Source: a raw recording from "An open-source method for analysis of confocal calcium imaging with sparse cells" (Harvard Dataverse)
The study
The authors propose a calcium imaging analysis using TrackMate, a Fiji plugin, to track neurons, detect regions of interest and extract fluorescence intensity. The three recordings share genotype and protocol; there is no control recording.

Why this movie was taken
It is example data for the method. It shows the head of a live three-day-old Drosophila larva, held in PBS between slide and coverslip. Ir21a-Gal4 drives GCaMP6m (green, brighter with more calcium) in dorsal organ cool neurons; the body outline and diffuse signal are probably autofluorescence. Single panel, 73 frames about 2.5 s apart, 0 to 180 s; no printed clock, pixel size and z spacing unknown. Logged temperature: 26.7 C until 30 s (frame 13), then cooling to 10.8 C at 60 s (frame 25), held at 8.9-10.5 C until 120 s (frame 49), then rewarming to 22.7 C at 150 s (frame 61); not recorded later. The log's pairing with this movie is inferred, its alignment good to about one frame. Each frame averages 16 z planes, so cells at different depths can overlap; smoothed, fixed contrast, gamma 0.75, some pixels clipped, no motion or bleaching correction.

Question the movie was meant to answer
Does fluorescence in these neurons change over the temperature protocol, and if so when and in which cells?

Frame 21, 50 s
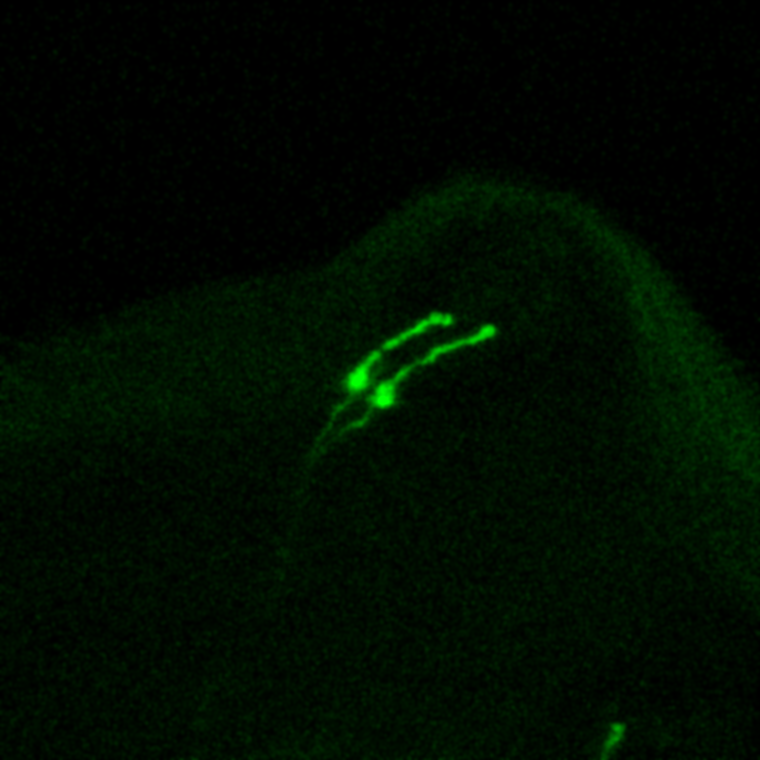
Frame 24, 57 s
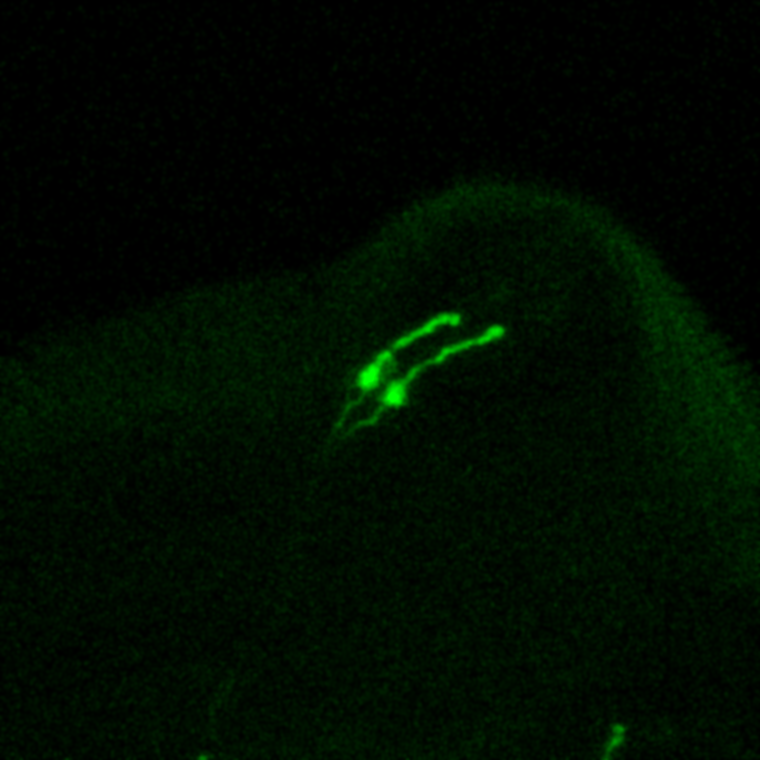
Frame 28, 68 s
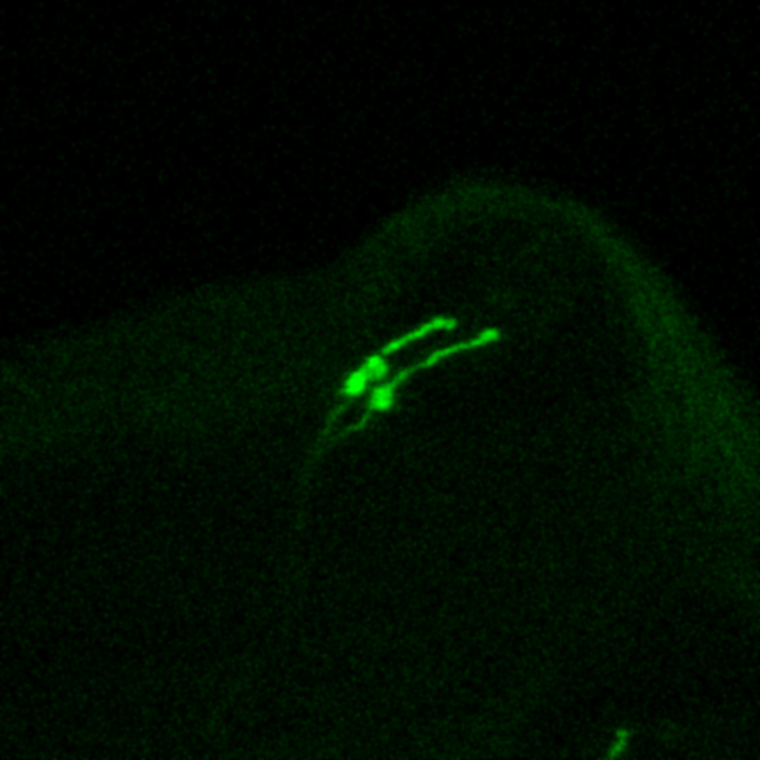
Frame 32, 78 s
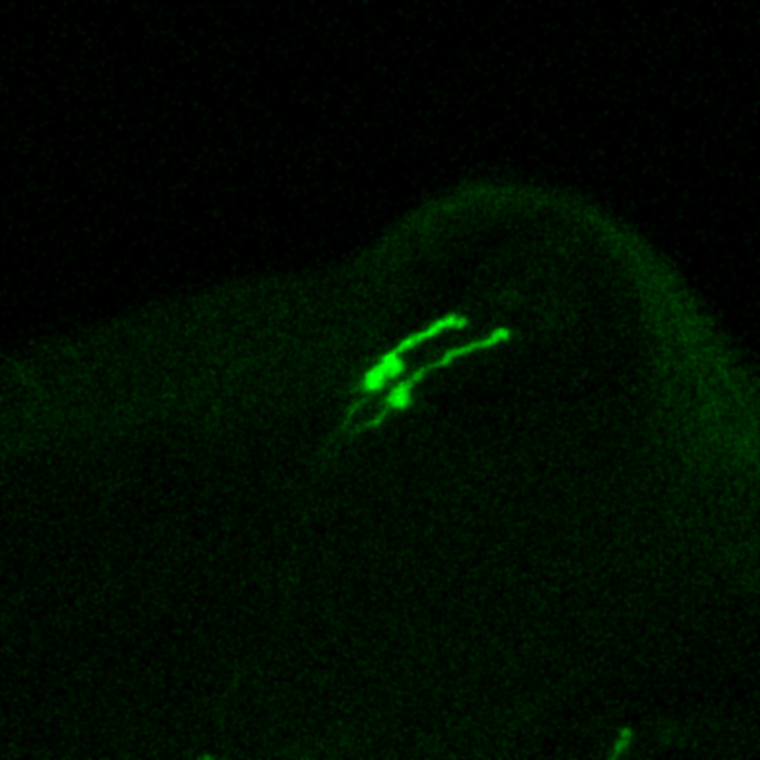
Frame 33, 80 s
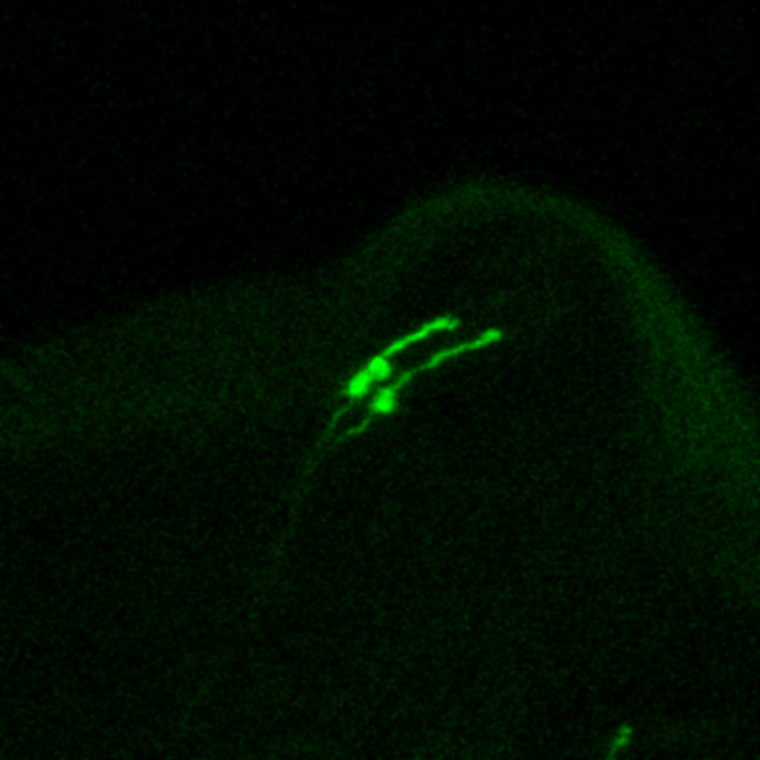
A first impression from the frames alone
A third cool cell answers about 25 s after its neighbours, then switches off together with them. Seen: this body stays a dim patch while the rear upper and lower bodies are already near the display ceiling at 35-50 s. It then brightens progressively from about 55 s to about 75 s. At 65-68 s it is bright in nearly the posture in which it was dim at 50-52 s, and it stays bright through later movements, so focus alone explains it poorly. It dims with the others from 122 s. Known: other work cited in the notes describes two fast A-type cool cells and one slower, most anterior B-type cell, but places the B-type response near 26 °C. Inference: this may be a B-type cell with a delayed or much colder threshold, a slow integrator of cold, or a cell whose excitability was altered by the preparation. A slow ON combined with a synchronous OFF would suggest that its activation, rather than its calcium clearance, is the unusual step.

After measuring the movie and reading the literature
One cold-sensing neuron brightens half a minute late
In one of three cooled fly larvae, two cold-sensing neurons light up within seconds while a third, more forward cell stays dim for about 25 seconds, then brightens and switches off together with them on rewarming; the other two larvae showed no such late rise.

One late cell in 1 of 3 larvae: that is the whole count. The late rise was not found in 2 of 2 other recordings, where a faint anterior patch, probably the third body, stays flat in the cold while two fast cells respond. Raw z planes, a calcium-insensitive marker, a B-specific label and other temperature steps were not available, so cell identity and cause are untested.

Seen: two bodies reach half-rise at 31 and 32 s as cooling starts. The forward body, measured beside the dendrite that crosses it, reads 9.8 at 40-52 s against 7.3 before cooling, begins to rise at about 54 s, is half-way at 64 s and level by about 72 s at 83. All three fall together at 123-124 s, within one frame.

Could the image processing make this? Each frame averages 16 planes, so the rear cell's dendrite lies over the forward body, and a shift in z could carry a cell into the stack. Against these, the body is dimly visible at rest, forms a ring while it brightens, and differs sevenfold between frames 22 and 30 with similar projected posture. Clipping of the neighbours and weaker tracking before frame 15 make the lag approximate, not absent.

Measurements against the reading: a spot centred on the body steps up early, to 28 at 35 s, so a small early response under the dendrite is possible; control spots rise modestly with the neighbours; the upper dendrite shows no late step; and the signal correlates 0.50 with sideways drift, though 0.93 with time.

The likeliest reading is ordinary in kind. The nearest paper I opened, PMC11459462, reports that B-type cool cells are the most anterior and take longer to activate, while the two A-type cells respond together. What may be left as new is the size of the lag in this one cell, with a 10% rise near 13 C against a cited B threshold of about 26 C, and the shared OFF. A colder threshold (this movie is the coldest), slow integration and a preparation-weakened cell all remain possible. The silent anterior patches in the other larvae and the published hypertonic weakening of B cells lean towards the last, but no osmotic history is recorded.

The record is silent on this cell and the preprint was not readable. PMC8055001 averages seven cells from three larvae, possibly these, which would hide one late cell. Klein et al. 2015 was not available, so a similar trace may already be in print.

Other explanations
Why this B cell is so late (all untested):
1) Preparation-altered excitability, for example osmotic. FOR: 3 larvae differ; PMC11459462 reports weaker B but not A responses after long sucrose exposure. AGAINST: no osmotic history recorded. About 0.45 within the B reading.
2) Slow integration or recruitment by neighbours. FOR: most of the rise occurs in near-constant cold. AGAINST: no rise in 2 of 2 other larvae over 90 s from cooling onset. About 0.35.
3) Colder threshold, 10-13 C. FOR: this movie is the coldest (8.9-10.5 versus 10.0-11.1 and 10.6-12.0 C). AGAINST: small differences; rise continues after temperature levels. About 0.2.
Other readings of the late body:
4) Focus or rotation in z. FOR: 0.50 correlation with x shift; z planes unavailable. AGAINST: body visible at rest, similar projected posture f22 and f30, ring-shaped body while dim, stays bright through later movements. About 0.1.
5) Bleed from the rear cell or its dendrite. FOR: centred ROI and control spots rise somewhat. AGAINST: off-dendrite step far larger and later. About 0.05.
6) A late A-type or other Ir21a-Gal4 cell. About 0.1.
7) Cold damage. AGAINST: prompt reversal on rewarming. About 0.05.

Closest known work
Nearest opened: PMC11459462. Same: driver, indicator, age, two concurrent A cells, B most anterior and longer to activate (Supplementary Figure 5A, not viewable), B selectively weakened by hypertonic exposure. Left as new, if anything: the size of the lag in one cell (24-33 s, 10% rise near 13 C) and its OFF within one frame of the neighbours; the passages read give neither.
PMC8055001 (opened): 60 s hold, cells averaged, rapid fall on warming.
PMC4851551 (opened): three DOCCs, no A/B split in passages read.
PMC9701816 (opened): no A/B timing found.
PMC10641456 (opened): no match.
Klein et al. 2015, PMC4299240 (not in open collection) and Hernandez-Nunez et al. 2021 (not found): known only as cited.

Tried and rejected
Centred ROI: contaminated by the rear dendrite. Dendrite and tips as independent readout: no late step and no separable late knob, so no support. First crop missed the upper bodies, redone in a check. Late rise in other movies: sought, not found in 2 of 2. Posture as cause: disfavoured in projection, not excluded in z. Threshold versus delay: not separable with one protocol.

